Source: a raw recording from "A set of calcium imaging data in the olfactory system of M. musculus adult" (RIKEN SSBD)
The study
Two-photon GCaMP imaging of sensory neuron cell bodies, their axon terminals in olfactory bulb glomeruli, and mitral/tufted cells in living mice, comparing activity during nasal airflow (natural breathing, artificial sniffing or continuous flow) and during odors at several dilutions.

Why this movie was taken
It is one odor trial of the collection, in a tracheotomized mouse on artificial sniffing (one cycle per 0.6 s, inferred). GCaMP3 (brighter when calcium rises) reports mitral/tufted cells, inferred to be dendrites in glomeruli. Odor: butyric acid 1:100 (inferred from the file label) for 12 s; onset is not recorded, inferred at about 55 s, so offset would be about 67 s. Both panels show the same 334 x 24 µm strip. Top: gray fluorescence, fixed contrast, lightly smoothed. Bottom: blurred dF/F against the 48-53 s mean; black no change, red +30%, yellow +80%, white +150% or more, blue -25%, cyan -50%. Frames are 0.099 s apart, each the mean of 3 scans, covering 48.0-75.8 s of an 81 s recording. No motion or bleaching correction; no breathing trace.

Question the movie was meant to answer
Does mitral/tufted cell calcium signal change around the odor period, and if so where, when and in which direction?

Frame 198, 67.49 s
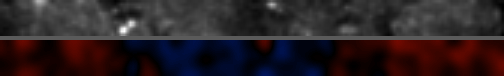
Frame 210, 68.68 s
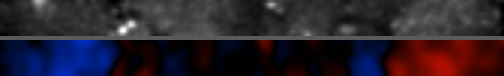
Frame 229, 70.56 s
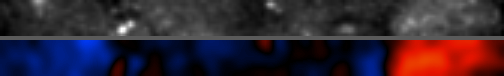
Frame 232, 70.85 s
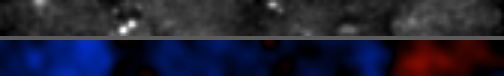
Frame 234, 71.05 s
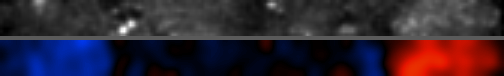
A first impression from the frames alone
After the odor, glomeruli excited together split: one beats harder, the others sink below baseline for at least 8 s. Seen: all three sites were strongly excited during the odor. By 68.7 s the opposite end falls to about -12% and the narrow zone to about -9%. Both hold there to the end with almost no sniff beat, while the far end beats well above its pre-odor size. The sign flips sharply at the border between the narrow zone and the far end. The drop ends within about 2 s of offset and then stays flat, which argues against bleaching; strip-wide dimming cannot explain opposite signs. Established: periglomerular, short-axon and granule cells can inhibit output cells, and output calcium tracks glutamate input. Inference: a brief odor leaves a glomerulus-specific change in gain, so the airflow-driven map after the odor differs from the one before. The earlier notes report the same sequence in three other trials of this field.

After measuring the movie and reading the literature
After a smell, neighbouring glomeruli go opposite ways
In all four recordings of one spot in a mouse's smell centre, after 12 seconds of a rancid-butter smell two sites that had been strongly switched on went quiet, one of them clearly below its starting level, while a third pulsed with each artificial sniff about three times harder than before.

The tests that would settle the cause (blank-valve trial, odor sensor at the nose, imaging of sensory terminals) cannot be run with these files. What follows counts four trials of one field and one odor, presumably in one animal.

Butyric acid strongly excited output-cell dendrites at both ends of this olfactory bulb strip and in a narrow zone beside the far glomerulus. When it stopped, the sites parted. In 4 of 4 trials the left end settled 18-26% below its starting fluorescence in the gray panel (8-12% in the color map, whose detector offset was not removed), and its brightest late value was below its dimmest value before odor. Its sniff-locked beat shrank four- to eightfold, although an injected beat of the old size would have been seen. The narrow zone also fell in 4 of 4, but passed the below-minimum test in none, and part of its small remaining beat may be spread light: it returned to its quiet floor. In 4 of 4 the far glomerulus dipped briefly, then beat about three times harder than before odor, peaking 4-7 s after offset and easing in 3 of 4.

I find no imaging fault that explains this. Sideways drift is tiny, bright spots keep their contrast, the far increase is present without dividing by baseline, and the left-to-middle ratio is restored before the next-numbered trial. Averaging three scans cannot make opposite signs. Axial drift is tested only by proxy.

The cause is untested. The left silence is probably neural, from tired sensory input or from inhibition; published work supports a peripheral part. Against a purely local effect, the middle zone also dims slightly and beats less. The far beat could be a trace of sticky acid driving the most sensitive glomerulus, since it responds first and most and eases late. Its growth from near zero argues against simple clearance. Its phase lies between airflow and odor, which decides nothing. A gain change in clean air, the reader's view, remains possible but less likely than not.

The source paper was not found, and the record says nothing on this. Suppression of odor-excited mouse glomeruli after offset is already published (PMC13066794), and the left end fits it. What may be new is a glomerulus excited during odor whose sniff beat then grows beside silenced ones.

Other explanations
1. Glomerulus-specific change in circuit gain with no odor left (reader's view), about 0.3 for the far end.
- For: growth after an initial dip; opposite signs next door; middle beat does not grow (4/4).
- Against: clean air unproven; post phase shifted from pre-odor airflow phase; late easing in 3/4.

2. Residual odor driving the far glomerulus, which inhibits the others, or residual odor suppressing their sensory neurons; about 0.3 as source of the left/narrow silence. Would explain both signs.
- Against: the drop is flat while the far beat grows.

3. Sensory adaptation alone for the silence, about 0.35.
- For: PMC4585128, PMC8059884.
- Against: does not explain the far end.

4. Bleaching, about 0.02. Against: most active site ends brightest; floor flat; left/middle ratio restored at the next-numbered trial.

5. Motion or focus, about 0.04. Against; opposite signs; beat lost.

6. Global airflow change at valve closing, about 0.07. Against: middle beat shrinks in 4/4, so airflow did not rise. For: that same shrinkage could mean weaker flow, which might contribute to lost beats at the left but not to the far increase.

7. Processing. Averaging 3 scans (0.099 s against a 0.6 s beat) and smoothing cannot create opposite signs; blur can spread far-end light into the narrow zone; dF/F division is excluded for the far beat by undivided values.

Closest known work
Nearest: PMC13066794 (opened). Same: mouse mitral/tufted dendrites in glomeruli, two-photon; odor-excited glomeruli are suppressed after offset and others become active, anticorrelated, for seconds. Differs: GCaMP6f, 4 s OFF windows, population vectors; no artificial sniffing found in the passages read. Left as new: loss of the sniff-locked beat at the quiet site, and a glomerulus excited during odor whose sniff-locked beat then grows beside it. I did not find either in the passages read.

PMC4585128 (opened). Same: reduced M/T glomerular response after long odor, attributed to periphery. Differs: later test pulses over minutes, wide-field, 30 s odor.

PMC8059884 (opened). MT suppression accompanied by glutamate drop; mainly during odor; some glutamate responses return slowly after offset.

PMC3610170 (opened). Sniff-driven MT glomerular calcium; offset responses tied to sniff bursts in awake mice, unlikely under fixed artificial sniffing.

PMC11908152 (opened). Interglomerular suppression and high-affinity glomeruli against concentration; nothing post-odor in passages read.

PMC8127944 (opened). No post-odor result in passages read.

PMC3578271 (abstract only). Juxtaglomerular neurons code odor offset.

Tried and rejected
- Duplicate frames, saturation: none or negligible.
- In-plane drift, with artificial shifts as positive control: too small. Focus: bright-spot contrast stable.
- Bleaching: rejected from opposite signs and restored left/middle ratio.
- Detection failure for the left beat: rejected by injection.
- dF/F scaling: undivided far beat also rises about threefold.
- Baseline choice: left drop unchanged; narrow drop shrinks in all four trials.
- Strict below-minimum test: passed by the left end 4/4, failed by the narrow zone 0/4.
- Global airflow rise: rejected, middle beat shrinks.
- Phase test for airflow or odor drive: falls in between, not decisive.
- Trial 18: not available.

